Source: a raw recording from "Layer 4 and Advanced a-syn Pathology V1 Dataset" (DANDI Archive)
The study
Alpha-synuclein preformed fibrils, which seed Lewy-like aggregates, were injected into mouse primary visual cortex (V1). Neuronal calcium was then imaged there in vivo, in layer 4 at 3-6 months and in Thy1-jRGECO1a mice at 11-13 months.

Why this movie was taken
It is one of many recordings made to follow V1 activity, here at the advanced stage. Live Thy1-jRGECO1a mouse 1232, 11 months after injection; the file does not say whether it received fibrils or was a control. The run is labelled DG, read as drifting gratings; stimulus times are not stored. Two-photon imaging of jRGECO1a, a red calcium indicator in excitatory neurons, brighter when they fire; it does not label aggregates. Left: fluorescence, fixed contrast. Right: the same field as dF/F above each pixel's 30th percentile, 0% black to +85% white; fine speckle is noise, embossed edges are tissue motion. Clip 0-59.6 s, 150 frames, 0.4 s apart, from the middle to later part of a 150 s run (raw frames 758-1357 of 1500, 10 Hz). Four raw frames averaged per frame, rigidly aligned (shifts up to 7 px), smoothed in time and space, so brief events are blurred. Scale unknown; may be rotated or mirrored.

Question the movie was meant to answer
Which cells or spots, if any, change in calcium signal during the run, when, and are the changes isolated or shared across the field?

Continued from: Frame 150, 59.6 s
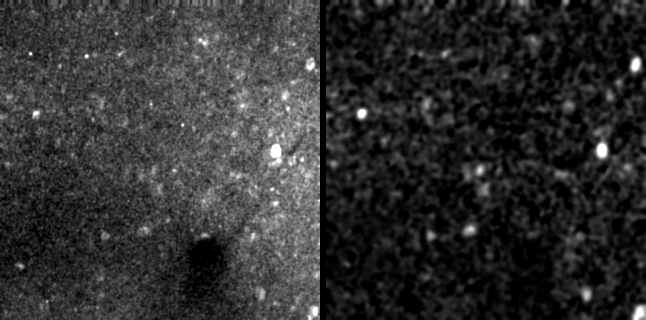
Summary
In V1, firing excitatory neurons admit calcium and jRGECO1a brightens; in Thy1-jRGECO1a mice the signal halves within about 0.1-0.2 s of the last response (PMC6181368). Here two kinds of change run together. A few small cells or neurites carry local signals: a central cell at 6.8, 11.6, 14.4 and 42.8 s, a structure above the dark gap at 13.2, 22.4 and 39.2 s, a probable soma beside the vessel-like shadow at 40.4, 44.4 and 51.2 s, and a second central cell at 50.8, 56.0 and 58.0 s. One small bead brightens at 0.8 s and then every four seconds, fifteen times, to 57.2 s.

The neuropil also swings as a whole, by about 10% peak to dip, with dips at 5.6, 9.6, 33.2, 37.6 and 46.0 s. Sharp calcium-insensitive points stay steady through these dips, so shared calcium is more likely than optics, blood absorption or depth. The tissue was clearly displaced in depth at 0-2.4, 27-29.6, about 52.4-57 and 58.4-59.2 s; the neuropil was highest in the first three and raised in the last, so movement and activity cannot be separated there. The movie cannot show any effect of alpha-synuclein.

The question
Both isolated and shared changes occur. The firmest local one is the four-second bead, which rises in every cycle while its surroundings do not. The central cell, the body beside the shadow and the second central cell at 50.8 s are also strong candidates, since each brightens while sharp points stay steady. They fire in different cycles, so cell activity is sparse and staggered. The neuropil changes are shared across the field, as in other V1 recordings with gratings (PMC5519560). The bead chains at 0.8 and 28.8 s, and joint changes in the two-lobed body, field-edge spot and opposite-side spot at 27-30 and 54-59.6 s, coincide with displacement and are poor evidence for shared firing. Without stimulus times, no response can be assigned to a particular grating, but a four-second stimulus cycle is likely.

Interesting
1. The bead's four-second rhythm probably follows the stimulus cycle. A weak four-second component appears in the neuropil too, peaking about 1.6 s before the bead, and in four other runs labelled DG (three mice in all) but not in the one spontaneous run examined. Confidence is high for the bead's rhythm, moderate for the stimulus as its cause; the neuropil component alone is not statistically secure in this movie. Perhaps the bead answers stimulus offset or another phase. Stimulus triggers or a blank-screen run would test it.

2. The tissue seems to revisit one displaced depth: the texture near 0.8, 28.8, 54 and 59 s is alike, and the same beads or pair reappear. Neuropil is raised each time. Running or arousal could both shift the brain by microns and raise visual responses (PMC7318612). I am fairly confident of the displacement, not of its cause. Running and pupil records with fast z-stacks would separate them.

3. Sharp points stay bright through every neuropil dip and dim only with displacement. They are probably lysosomal jRGECO1a, which co-localises with LAMP-1 and does not respond to calcium (PMC4846379); lipofuscin is possible in an old mouse. They serve as built-in depth markers. LAMP1 staining, with phospho-synuclein staining to check for nearby aggregates, would tell.

